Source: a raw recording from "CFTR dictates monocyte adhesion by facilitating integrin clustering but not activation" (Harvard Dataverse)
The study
The authors ask how the chloride channel CFTR, mutated in cystic fibrosis, affects monocyte adhesion and the integrins behind it. The flow-chamber recordings cover three experiment days, with or without the chemokine CCL2 and with 0, 10 or 50 µM CFTR inhibitor, so that cell behaviour under flow can be compared between conditions.

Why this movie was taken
It is one field of the condition with CCL2 and no inhibitor. The monocytes' source is not recorded for this assay (human blood monocytes are used elsewhere in the study). The paper describes a chamber coated with P-selectin and ICAM-1. Greyscale is transmitted light with DIC-like relief; nothing is fluorescent, so integrins cannot be seen. Flow runs right to left (inferred from motion); dark bands at top and bottom appear to be channel walls. The field is 512 x 512 px, about 0.97 µm per pixel (inferred). All 30 raw frames are shown, 0.1 s apart (inferred), 0 to 2.9 s, with fixed contrast and no registration. Nothing is recorded as added during the movie. Shear stress and time since flow began are unknown, and cell density differs between fields. 'Adherence' names the assay, not each cell's behaviour.

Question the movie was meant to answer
Over about 3 s of flow, which monocytes keep their position, which move, and how?

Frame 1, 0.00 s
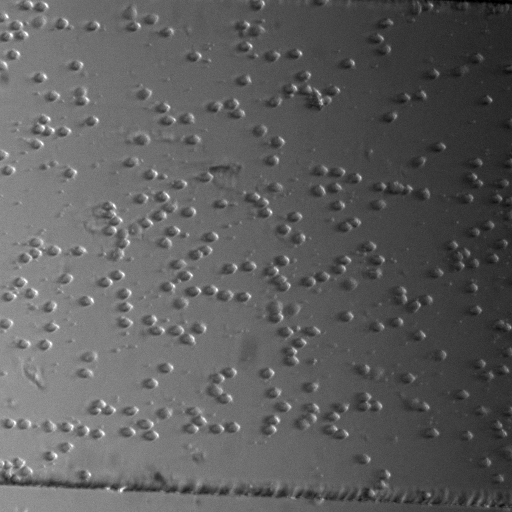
Monocytes here meet a stand-in for inflamed vessel wall: a surface described as coated with P-selectin and ICAM-1, under flow from right to left. In other leukocyte studies, PSGL-1 on the cell forms brief bonds with P-selectin, which break at the rear and re-form at the front so that the cell rolls. CCL2 signals through CCR2, a G-protein-coupled receptor, to switch β2 integrins such as LFA-1 and Mac-1 toward high affinity; these grip ICAM-1 and stop the cell. CFTR is uninhibited, so this field supplies CCL2-treated behaviour against which inhibited cells can be compared. Integrin state is invisible here and must be inferred cautiously from motion.

Well over a hundred monocytes already lie on or near the substrate, so accumulation preceded the recording. Most are compact and rounded, roughly 12–14 µm across, without obvious spreading, as expected of rolling or recently arrested cells. Many sit in pairs, short chains and small clusters, possibly because bound cells capture or slow those passing, though crowding could also do this. A few blurred cells may lie above the focal plane or be moving. One frame cannot separate arrested from rolling cells; position over the next 3 s will.

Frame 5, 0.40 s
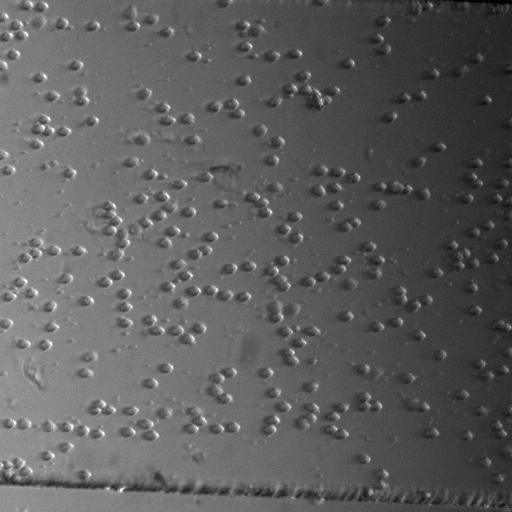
The monocytes are already split into two behaviours. The great majority hold their position against the flow, consistent with firm adhesion, while a scattered few creep downstream. A cell near the lower wall advances about 2–3 µm in small increments while its close neighbour stays put. Several others, including one at the downstream side of a central cluster and a lone cell far upstream, gain only about 1–2 µm. That is roughly 2–7 µm/s, consistent with the slow selectin-supported rolling seen in other leukocyte work, where bond turnover limits the pace. Because movers and holders lie side by side, cell-to-cell differences in bonds probably matter more than local flow; high-affinity β2 integrins on ICAM-1 could explain the holders, but this cannot be seen.

Beside the upper wall, one monocyte lets go and is caught again. At 0.3 s a faint image of it remains at its old position while another appears about 30 µm downstream, and at 0.4 s only the downstream one is left, so this is almost certainly a single cell moving at hundreds of µm/s. New surface bonds probably braked it within about 0.1 s. Rolling slower than about 2 µm/s would still look like arrest over this interval.

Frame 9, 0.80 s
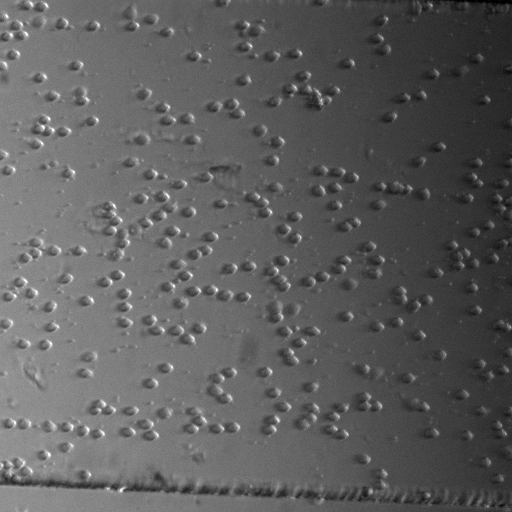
Both populations persist: most monocytes still hold against the flow, while the same small minority keeps creeping, so the movers are more likely rolling than settling once. The roller near the lower wall gains about 4 µm, against 2–3 µm in the previous interval. This unevenness fits rolling on few, stochastic bonds, although the measurement is coarse. A cell in the upstream half advances about 1.5 µm and two beside the upper wall about 2 µm as nearby cells remain fixed; one of these two is the monocyte just caught again, so its new bonds slow it without stopping it at once. P-selectin–PSGL-1 turnover probably sets this pace, but it cannot be seen.

At the far upstream edge, a monocyte appears just beside a stationary one by 0.7 s, showing that cells are still being delivered. Whether it is caught or merely passing needs the next frames. The clusters and chains mostly stay intact, and no holder is clearly swept away. That supports sustained adhesion, with high-affinity β2 integrin a plausible but untested cause.

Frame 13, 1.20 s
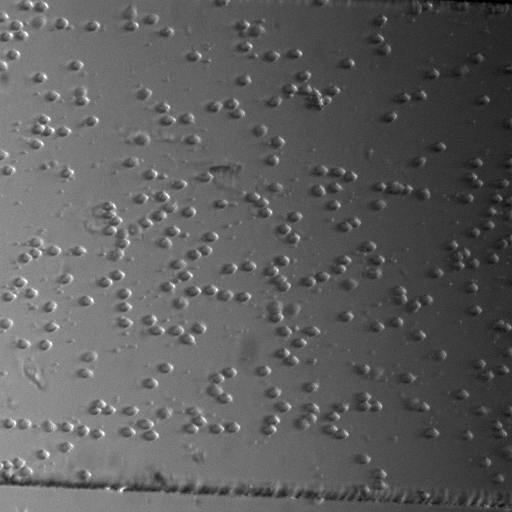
The upstream newcomer is not arrested: a monocyte that is probably the one just delivered slips past its stationary neighbour, moving about 10 µm downstream with a slight sideways drift. At roughly 24 µm/s, in uneven steps of about 1–4 µm, it outpaces the other rollers but does not jump away, so it is more likely held by brief, sparse bonds than drifting free. P-selectin tethering would explain this, though hydrodynamic slowing near the surface is possible. Contact with a held cell was evidently not enough to stop it.

In the lower central field, one member of a touching pair shifts about 4 µm downstream while its partner holds, so being neighbours does not make cells share adhesion. The lower-wall roller gains only about 1 µm, much less than before, which fits uneven bond turnover. The monocyte caught again beside the upper wall now moves less than 1 µm, so a cell that let go can return to near-holding within about a second. Most cells still hold and none is swept away; in this CCL2 field slow movers lie alongside apparently arrested cells.

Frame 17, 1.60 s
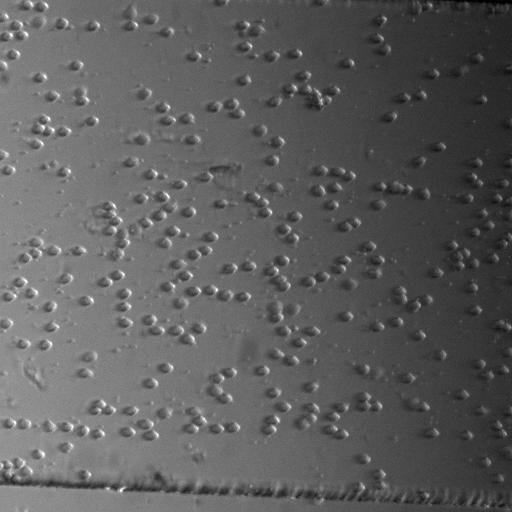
The tethers of individual rolling monocytes are loosening and tightening from moment to moment while most neighbours hold. The lower-central pair is coming apart: the member that had shifted about 4 µm now advances another 6–7 µm, stepping further each time until the two cells no longer overlap, and its partner stays fixed. This suggests it lost load-bearing bonds to the surface, though release of cell–cell contact could also have freed it. The lower-wall roller gains about 5 µm after only 1 µm, a change large enough to support the idea of uneven bond turnover.

The upstream newcomer is being braked. It covers about 7 µm by 1.4 s, near 30 µm/s, then only about 2 µm in the next 0.2 s, so it has probably gained or strengthened bonds, though slow movement is not yet arrest. Two other creeping monocytes, one beside the upper wall and one at the edge of a central cluster, move no more than about 0.1 µm after earlier creep of 4–5 µm. Rollers can therefore pause here; whether P-selectin bonds or β2 integrin hold them cannot be told. A few others creep 2–3 µm.

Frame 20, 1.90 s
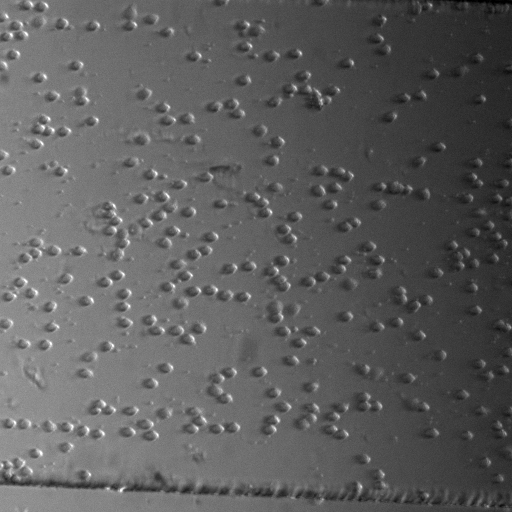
Adhesion now fails completely for one monocyte, which is then caught again far downstream. The downstream member of the lower-central pair, which had been slipping in growing steps, is gone by 1.7 s while its partner holds. Its last surface bonds probably broke in a cascade, each loss putting more drag on those remaining. At 1.7 s a faint motion smear runs about 125 µm downstream from its last position, and by 1.8 s a monocyte sits in a previously empty spot in line with it, about 165 µm away and just upstream of a small group. This is almost certainly the same cell, carried at more than 1 mm/s. It shifts less than 1 µm by 1.9 s, so fresh bonds can brake a cell within about 0.1 s. P-selectin tethering is the likely cause, but this is too brief to call integrin-mediated arrest.

The upstream newcomer almost stops until 1.8 s, then moves about 2 µm and blurs at 1.9 s, as if its hold is loosening. A second monocyte slides in at the upstream edge, passing a holder by roughly 10 µm before slowing. The lower-wall roller gains about 2 µm, and most cells hold.

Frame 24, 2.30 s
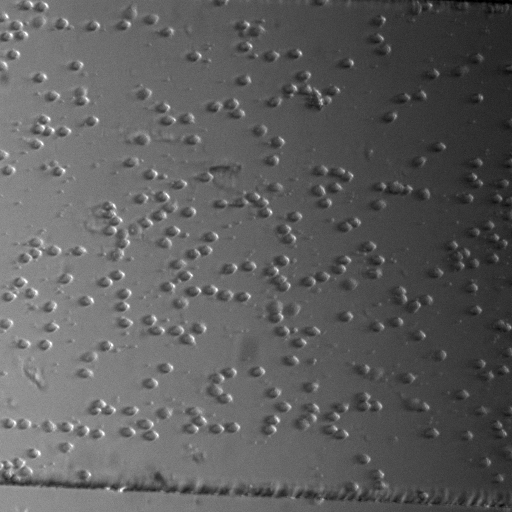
A monocyte that lost its hold upstream is now caught again among held cells. The upstream newcomer, nearly stationary shortly before, leaves its spot by 2.0 s. Faint motion smears at 2.0 and 2.1 s lead from there to the centre, where a slightly blurred cell appears against a three-cell group at 2.2 s, about 225 µm downstream. It is almost certainly the same monocyte, carried at more than 1 mm/s. By 2.3 s it has moved only about 5 µm further, toward a lone holder, so its speed has fallen roughly twentyfold. Brief P-selectin bonds, contact with held cells or shelter from the flow behind them could brake it, and none of these can be distinguished here; firm capture is unproven.

Rolling continues elsewhere: a cell beside a central foursome creeps about 5 µm in small steps while all four hold, and one by the upper wall slips about 6 µm, half of it in a single step at 2.2 s. The lower-wall roller gains only about 2 µm. Most monocytes still hold, consistent with firm adhesion, and none of these rollers clearly arrests.

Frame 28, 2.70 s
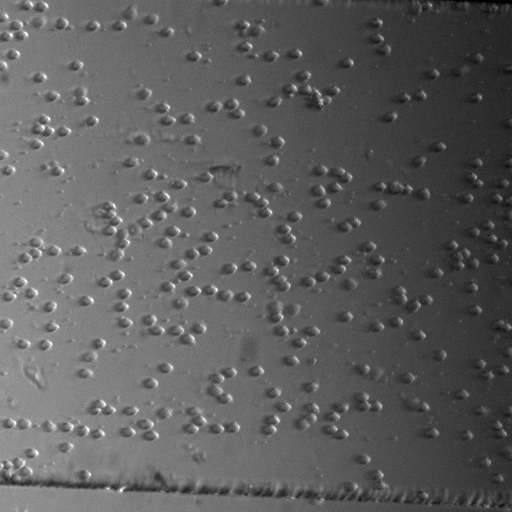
The monocyte re-caught in the centre is settling against a held cell. It moves only about 1 µm by 2.4 s, shifts diagonally downstream and sideways at 2.5 s, and by 2.6–2.7 s is a sharp, rounded cell almost at rest beside the lone holder. This strengthens the capture reading. P-selectin bonds, contact with the holder, or both could have braked it; 0.1–0.2 s of rest does not establish integrin-mediated arrest.

The other re-caught monocyte, far downstream, shows that holding can be temporary: it moves under 1 µm until 2.5 s, jumps about 6 µm by 2.6 s, then barely moves. Its load-bearing bonds probably failed and new ones caught it almost at once, as in stop-and-go rolling. In neutrophils on P-selectin, the breaking of a single membrane tether gives just such a forward jump [PMC4928115]. Two rollers by the upper wall gain about 3–4 µm, one of them after pausing for about a second; the lower-wall roller gains about 2 µm and the one beside the central foursome only about 1 µm. Most cells hold.

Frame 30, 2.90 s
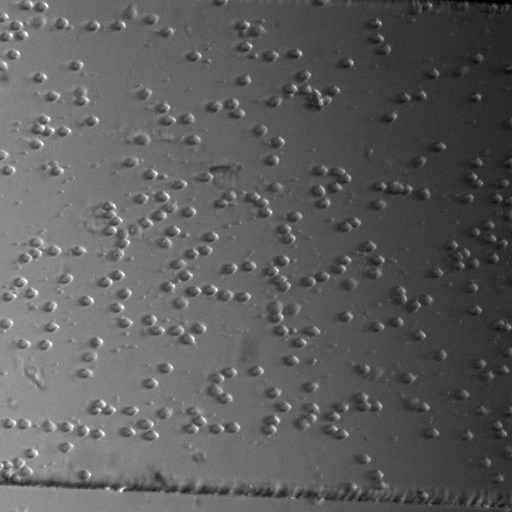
The recording ends with most monocytes still gripping the surface while weakly held ones give way in small steps. In the downstream half, one that had moved barely 1–2 µm until now slips about 4 µm, mostly by 2.8 s, while the cell just beside it holds; the re-caught monocyte nearer the lower wall creeps another 3 µm or so with a slight sideways drift. Such uneven motion fits a few P-selectin bonds breaking and re-forming. The re-caught central monocyte stays beside its holder, shifting no more than 1–2 µm. It has now rested there about 0.3 s, but β2-integrin arrest remains unproven. The upper-wall roller gains only about 1 µm.

Over 2.9 s, this CCL2-treated, uninhibited field therefore shows mostly sustained holding, with about nine in ten cells moving less than 1 µm, a small rolling or stop-and-go minority, and occasional loss followed by capture downstream. High-affinity β2 integrin on ICAM-1 could explain the holders, but very slow rolling remains possible for some, and attributing the behaviour to CCL2 or CFTR requires the comparison fields.

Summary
A monocyte stays on this surface only while its bonds outlast the drag of flow. In other systems, P-selectin bonds turn over and permit rolling, while CCL2-activated β2 integrins grip ICAM-1 and stop the cell. From 0 to 2.9 s most monocytes here hold, often in clusters, while a minority move at several tempos. The lower-wall roller covers about 19 µm (6–7 µm/s) in uneven steps. Three monocytes let go and are caught again. One beside the upper wall hops about 30 µm at 0.3–0.4 s. A member of the lower-central pair slips increasingly until 1.6 s, then flies about 165 µm in 0.1–0.2 s as its partner holds; it later slips about 10 µm between 2.3 and 2.9 s, so it was braked rather than arrested. A third enters upstream by 0.7 s, slides past a holder at about 24 µm/s, nearly stops by 1.8 s, lets go, and lands about 225 µm downstream at 2.2 s, settling beside a holder by 2.6–2.7 s. Motion smears link the last two departures to their landings.

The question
The movie answers this well for position and motion, but not for bonds. Of about 200 tracked monocytes, roughly nine in ten move less than 1 µm in 2.9 s and about one in twenty moves 2 µm or more. The movers are rollers (lower wall), creepers that pause, holders that later slip (one by the upper wall, mainly after 2.0 s), and cells that detach and are caught again, at more than 1 mm/s for the longest flights. Very slow rolling can still pass for arrest. In two fields without CCL2 a larger share, roughly a fifth or more, moved or was lost, against about one in twenty in another CCL2 field; this fits CCL2 favouring arrest, but cell density differs. One field with 50 µM CFTR inhibitor also held well (about 2% moved), so these few seconds show no inhibitor effect.

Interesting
Held monocytes may help stop others. The cell carried from upstream came to rest among held cells (2.2–2.9 s), and a central roller stopped as it nestled beside a neighbour. L-selectin–PSGL-1 contacts or flow shielding could explain this. Confidence is low to moderate, as another re-caught cell landed on open surface; block L-selectin and compare tracks at different cell densities.

Detachment may be a cascade. The lower-central cell's slips grew before it let go, as expected if fewer bonds share the load, but the upstream cell let go after nearly stopping. Confidence is moderate for the motion but low for the mechanism; film faster while varying shear and P-selectin density.

Neighbours under similar flow behaved differently throughout. Monocyte subsets differing in CCR2, PSGL-1 or integrin activation could cause this, as could patchy coating. P-selectin may also contribute to integrin activation: in neutrophils it activates β2 integrin locally within less than a second [PMC9692129]. Confidence is high in the difference, low in the cause; label CD14, CD16 and CCR2, add an activation-specific β2 antibody such as mAb24 at the end to limit disturbance of adhesion, and map the coating.

